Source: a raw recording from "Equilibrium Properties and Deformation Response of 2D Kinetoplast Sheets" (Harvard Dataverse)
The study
The authors film single purified kinetoplasts, sheets of thousands of interlocked mitochondrial DNA rings from the trypanosomatid Crithidia fasciculata, in microchannels, either at equilibrium or while an electric field drives them into a constriction. The sample is cell-free; the object is neither a cell nor a vesicle.

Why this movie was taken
It is one of ten equilibrium recordings, collected to characterise the sheets with no field applied; nobody chose it for a particular event. One kinetoplast is in a PDMS channel 2 µm deep, which holds the sheet face-on to the camera. The loading voltage was off and no stimulus is recorded. Grey is fluorescence of the DNA dye YOYO-1 (63x/1.4 oil objective). Walls are not visible. There is one panel, 12.8 x 12.3 µm, 0.0432 µm per pixel after 4x enlargement (raw pixel 0.173 µm, so fine detail is interpolated). 600 frames, 0.08 s apart, 0 to 47.92 s, each the mean of 4 raw frames taken at 50 frames/s. It is the first 48 s of a 100 s recording. Lightly smoothed, fixed contrast, no registration or bleach correction. No printed clock or scale bar; temperature unknown.

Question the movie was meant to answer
How, if at all, do the position, orientation, outline and brightness pattern of a confined kinetoplast vary over time with no field applied?

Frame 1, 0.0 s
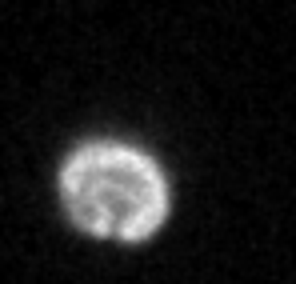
A kinetoplast is the mitochondrial genome of a trypanosomatid, built as one sheet. In *Crithidia fasciculata*, about 5,000 minicircles of roughly 2.5 kb, which encode guide RNAs for RNA editing, are each linked to about three neighbours, and some 25 much larger maxicircles carrying the rRNA and protein genes are threaded among them [PMC7810991]. In the cell, basic proteins pack the network into a disc about 1 µm wide. Freed of them, the network swells into a soft, shallow cup in other work. With no enzymes or energy source described here, solvent collisions should supply any motion, while the permanent links hold the network together. The recording asks how this sheet diffuses, turns and flexes at equilibrium.

The sheet now lies open and face-on, an oval about 4.4 by 5.2 µm, shorter across the notched side and far wider than its packed form. YOYO-1 reports DNA per projected area, so the brighter rim means more DNA along the line of sight there, probably from upturned cup walls, a denser edge, or both; in other work the network's edge stacks more rings [PMC6029474] and is enriched in maxicircles [PMC12604670]. A dim notch interrupts the rim, a short bright ridge runs inward from one of its lips, and beyond that ridge an arc of rim is dim. A faint band crosses the thinner interior. The notch may be a fold or a sparse patch; if it persists, it can serve as an orientation mark. One frame cannot show motion.

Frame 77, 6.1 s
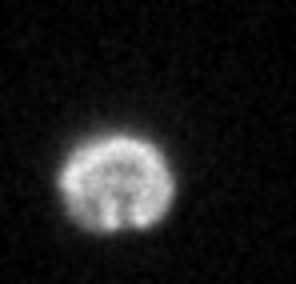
The kinetoplast jitters and flexes while its links keep the same regions in place, as expected of a sheet moved by solvent collisions. Its centre wanders by up to about 0.6 µm, first one way and then back past its start between about 3 and 5 s. That reversal argues against a strong steady flow. The network turns by about 12 to 15 degrees, judged by the notch, most of it in the first three seconds.

The notch persists while its gap narrows and widens, so it is a lasting feature of this network, not a passing ripple. Bright lips flank it. The ridge running inward from one lip blurs and nearly fades at 5.0 s, then is distinct again by 6.1 s. This favours edges curled or folded upward there, which can briefly tilt or open, though a sparse patch between them remains possible. The dim arc of rim beside the ridge also persists.

The outline barely changes: it stays oval and shorter across the notch, varying by only about 0.1 µm, so the linked network holds its overall shape against thermal bending. Dim interior patches rearrange from second to second, consistent with small undulations plus noise.

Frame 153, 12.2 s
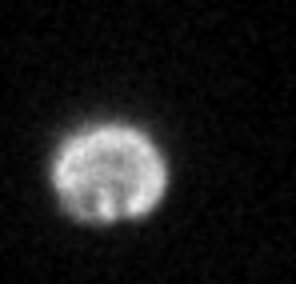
The kinetoplast keeps diffusing with no sign of a strong drive. Its centre drifts about 0.5 µm toward the notched side by about 9 s, then moves back roughly 0.8 µm, ending beyond its starting point. A three-second run in one direction is still compatible with a random walk. The sheet also rocks by about 12 degrees near 8.5 s and fully back by 10.6 s. Such limited turning is expected of a wide disc dragging on fluid between close walls.

Its outline flexes very little: the width across the notch stays within about 0.1 µm of 4.5 µm, and the oval keeps the same alignment with the notch. The oval is therefore a feature of this network over these 12 s and not a passing stretch. The small width changes die out within a few tenths of a second, as thermal bending of a soft sheet damped by fluid should.

The notch, its inward ridge and the dim arc beside it all persist through this motion. The ridge bends and dims at moments, for example near 7.7 s, but returns at the same site, which favours a pleat built into the linked network or held by its edge. The dim arc probably marks rim that is less upturned or has less DNA.

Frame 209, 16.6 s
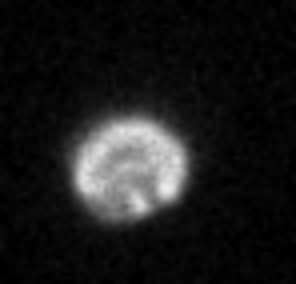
The kinetoplast now turns further than before, still in a way that fits thermal motion. The notch and the far end of the dim arc swing the same way, by about 25 degrees by 15.4 s, then back by about 8. Because both landmarks move together, the whole network is rotating rather than the notch slipping along its rim. Its centre first mostly jitters, then travels about 0.7 µm sideways after 14.4 s. That run is compatible with diffusion, though one track cannot exclude weak residual flow.

The ridge fades markedly near 13.6 s and is back by 14.4 s beside the same notch. While it is faint the sheet measures about 4.65 µm across the notch against its usual 4.5, and it narrows again as the ridge returns, which is what brief unfolding of a pleat would give; a small tilt or focus change could look similar. Chain-mail networks of this kind are thought to pleat readily because neighbouring rows of rings can tilt in opposite directions [PMC7810991]. Probably the pleat opens for a moment, then refolds where the linkage or edge favours it.

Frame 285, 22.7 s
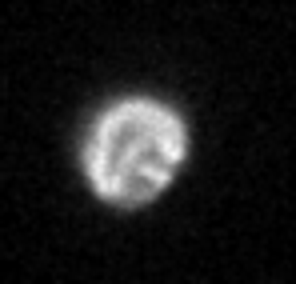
The kinetoplast makes another large turn, and the network again moves as one piece. The notch, its ridge and the far end of the dim arc all swing roughly 25 to 30 degrees in the same direction as before. About half of this comes by 18.6 s, followed by halting, partly reversed turning. A free disc this wide in water should turn about 30 degrees in six seconds, and close walls would cut that, so thermal torque suffices, though a weak swirl in the fluid cannot be excluded. Meanwhile its centre drifts about 0.8 µm, with a sideways step of about 0.4 µm in the last second.

The sheet stretches along its long axis to about 5.4 µm near 18.6 s and relaxes to about 5.1 µm by 22.7 s, a passing fluctuation about a lasting oval. Because that oval turns with the notch, it belongs to the network: the pleat, the edge or the linkage pattern must set it. The ridge bends, dims near 19.3 s and lengthens again. The interior band also turns with the sheet and is the same band seen in the first seconds, so it is probably a lasting fold rather than just passing undulations and noise. It stands out more from about 20 s although the sheet's edge is no sharper, so the crease may be deepening.

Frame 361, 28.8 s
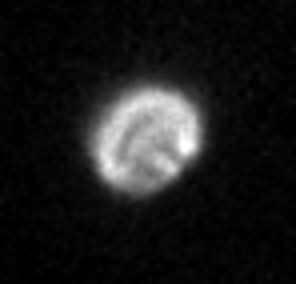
The kinetoplast mostly holds its place, and its slow turning reverses. The notch and the far end of the dim arc first turn together by about 10 degrees the same way as before, until 25.0 s, then swing back by about 15 degrees by 27.4 s. A reversal without a change of place fits thermal torque better than a steady swirl. Its centre jitters by about 0.2 to 0.3 µm until 27.8 s, then shifts roughly 0.45 µm in the last second, partly away from the dim arc. Steps of that size are ordinary for this sheet, which moves about 0.3 µm in a typical second. Slow flow cannot be excluded.

The oval is longest near 25.0 s, about 4.3 by 5.45 µm, and is back to about 4.4 by 5.2 µm by 28.8 s, so its length fluctuates around a lasting shape. The ridge curls inward at 23.8 s, dims near 27.2 s and is shorter and blunter by 28.8 s, while the opposite lip dims near 25 s, recovers by 27.3 s and ends as a compact bright spot. With the DNA linked in place, the lip is probably folding or tilting more steeply, stacking rings along the line of sight; a focus change could contribute. The interior band arches toward that lip at 27.8 s, then blurs, so this fold also flexes.

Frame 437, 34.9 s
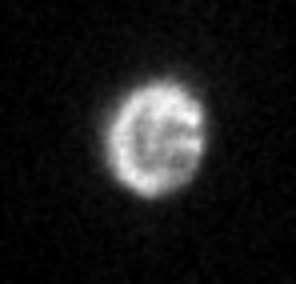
The kinetoplast makes its largest turn yet, about 40 degrees, and again turns as one linked body: the notch, its ridge and the far end of the dim arc all swing together. Over half the turn comes between 29.8 and 30.8 s, then it slows to a creep. This is more than three times the turn of a typical second, which is rare but still possible for thermal torque; a brief swirl in the fluid remains possible. Its centre ends only about 0.4 µm away, mostly from a late drift toward the notched side.

The long axis turns with the notch, and the sheet stays shorter across it, about 4.4 by 5.3 µm, as a built-in shape should. From about 32 to 33.5 s the rim beyond the lip opposite the ridge brightens by about a tenth, just as the ridge thins, and by 34.9 s the ridge is bright again. Total fluorescence does not change, so DNA is probably being stacked along the line of sight there for a second or two while the pleat loosens. The interior band sharpens over the same seconds, joins that thick rim and runs roughly along the long axis, then blurs. It is probably a crease that takes up width across the sheet. The lip's compact bright spot dims by 29.8 s and returns by 30.8 s, so that steep fold comes and goes.

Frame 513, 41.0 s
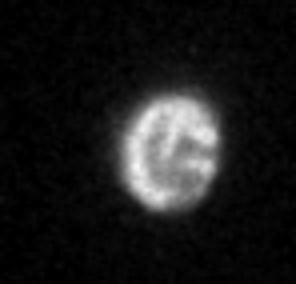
The kinetoplast turns only gently while its folds keep flexing, as expected when thermal kicks largely cancel. The notch and the far end of the dim arc creep back together by nearly 20 degrees by about 39 s, then return by about 10. The fast turn before this did not continue, which argues against a sustained swirl. Its centre drifts about 0.4 µm by 39 s and roughly 0.5 µm more in the next two seconds, obliquely toward the dim arc. A weak flow could do this too, but diffusion suffices.

The sheet stays about 4.4 by 5.2 µm and shorter across the notch, so its shape hardly responds to where it moves or how it turns. The lip opposite the ridge is compact and bright at 36.9 to 37.9 s and dimmer by 39 s. This steep fold therefore recurs at one site, probably a hinge set by the linkage or edge. The ridge changes in outline but stays distinct. The interior band blurs around 37 s and is sharp again by 41.0 s, ending inside the sheet, which fits a lasting crease that flexes or shifts in focus.

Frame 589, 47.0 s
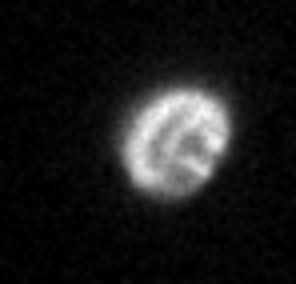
The kinetoplast resumes turning, again as one linked body and now back toward its earlier orientation. The notch, its ridge and the far end of the dim arc swing the same way by about 25 degrees, nearly all by 43.0 s, and then the sheet only rocks by about 5 to 8 degrees. A burst followed by a stall fits thermal torque, and the reversed sense argues against one lasting swirl. Its centre meanwhile shifts about 0.5 µm, away from the dim arc.

The long axis turns with the notch and the sheet keeps the same oval, so its shape belongs to the network rather than to the channel. The lip opposite the ridge is compact and bright at 42.0 s, weaker at 43 s and bright again at 45 to 46 s, further support for a hinge at that site. The ridge broadens, then ends thin and straight. The interior band blurs near 45 s and at 47.0 s curves toward the ridge's inner tip. Pleat and crease may be mechanically connected, but overlap in projection could look the same.

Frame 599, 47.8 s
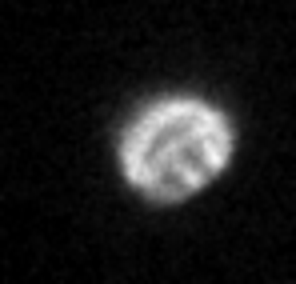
The kinetoplast makes only a small thermal-looking adjustment in this last 0.8 s. Its notch and the far end of the dim arc turn together by roughly 10 degrees, no more than its earlier rocking, and its centre shifts about 0.2 µm. Neither needs a drive.

The flexing is local and quick. The ridge broadens and ends shorter and blunter, while the opposite lip goes from a compact spot to a longer streak, so both edges of the pleat probably tilt or partly unfold within tenths of a second. The notched edge flattens, but the gap stays. The interior band blurs at 47.4 s and returns by 47.6 s; it still approaches the ridge's inner tip, which does not settle whether crease and pleat are joined.

Over 48 s, position and orientation wandered and the folds flexed, while the oval outline, notch, dim arc, ridge and interior crease kept their places in the network. That is how a permanently linked, thermally agitated sheet should behave.

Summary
A kinetoplast is a sheet of DNA rings joined by permanent links. Solvent collisions can move, turn and bend it, but cannot rearrange it unless DNA breaks. This one stays open and face-on throughout, an oval of about 4.4 by 5.2 µm that is shorter across its notch from the first frame to the last; the length-to-width ratio varies only a few per cent, mostly within tenths of a second. Its notch, inward ridge, dim arc and interior band hold the same places in the network and turn together. The network has turned about 35 degrees by 16.6 s and 70 by 25 s, swings back to about 55 by 28.8 s, reaches nearly 100 by 34.9 s, and returns to about 50 by 47.8 s. The ridge briefly fades (near 5.0, 13.6, 27.2 and 33.0 s), the opposite lip brightens repeatedly, the rim beyond that lip thickens at 32 to 33.5 s, and the interior band sharpens and blurs. These probably are folds flexing in a network whose connections do not change.

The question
The movie answers this clearly for what varies, but only partly for why. The kinetoplast's centre ends about 3.3 µm from its start (0.0 and 47.8 s), with stalls and reversals between. Its orientation wanders by nearly 100 degrees and partly reverses (0.0, 28.8, 34.9, 47.8 s). Its outline barely changes. The brightness pattern has a lasting part (rim, notch, dim arc, ridge, interior band) and a flickering part (how strongly ridge, lip and band stand out); total fluorescence is steady to within about 2%. Turning fits thermal motion, typically 7 degrees in one second and 20 in six. Steps over a few seconds fit diffusion at about 0.02 µm² per second, which predicts about 1.9 µm in 48 s. From about 9 to 44 s the sheet goes about 3.6 µm, mostly one way, about twice what that predicts, so a weak flow probably adds to diffusion. Another field-off recording in the set drifts steadily by about 18 µm in 40 s, so such flow does occur. Projected brightness cannot separate folding from DNA density or focus.

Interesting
1. The notch, ridge and opposite lip act as one lasting, flexible pleat. The linkage or a stiff edge may set it, or damage during purification may have. Maxicircles are enriched at the rim in other work, and simulations suggest they act like an elastic band that buckles the sheet [PMC12604670]. I am confident that the pleat persists, but not of the cause. Three-dimensional imaging, then atomic force or electron microscopy of many networks, would show whether it is a fold or a gap.

2. The dim arc always lies on the same side of the notch, so the sheet never flips, as expected for a wide sheet in a shallow channel. The arc itself may be less upturned rim or may have fewer rings. Minicircles are reattached at the edge during replication; that this leaves an uneven rim is a guess. Networks from synchronised cells, with probes for minicircles and maxicircles, could test it.

3. The oval and the interior crease are present from the start, but the crease stands out roughly a quarter more after about 20 s, while the sheet's edge gets no sharper. This may be slow refolding, which I favour moderately; a slight tilt is possible, and light-induced DNA nicking is less likely because mercaptoethanol, present here, is used to suppress it [PMC3799460]. The remaining 52 s, analysis in the notch's frame and lower light doses would help separate them.

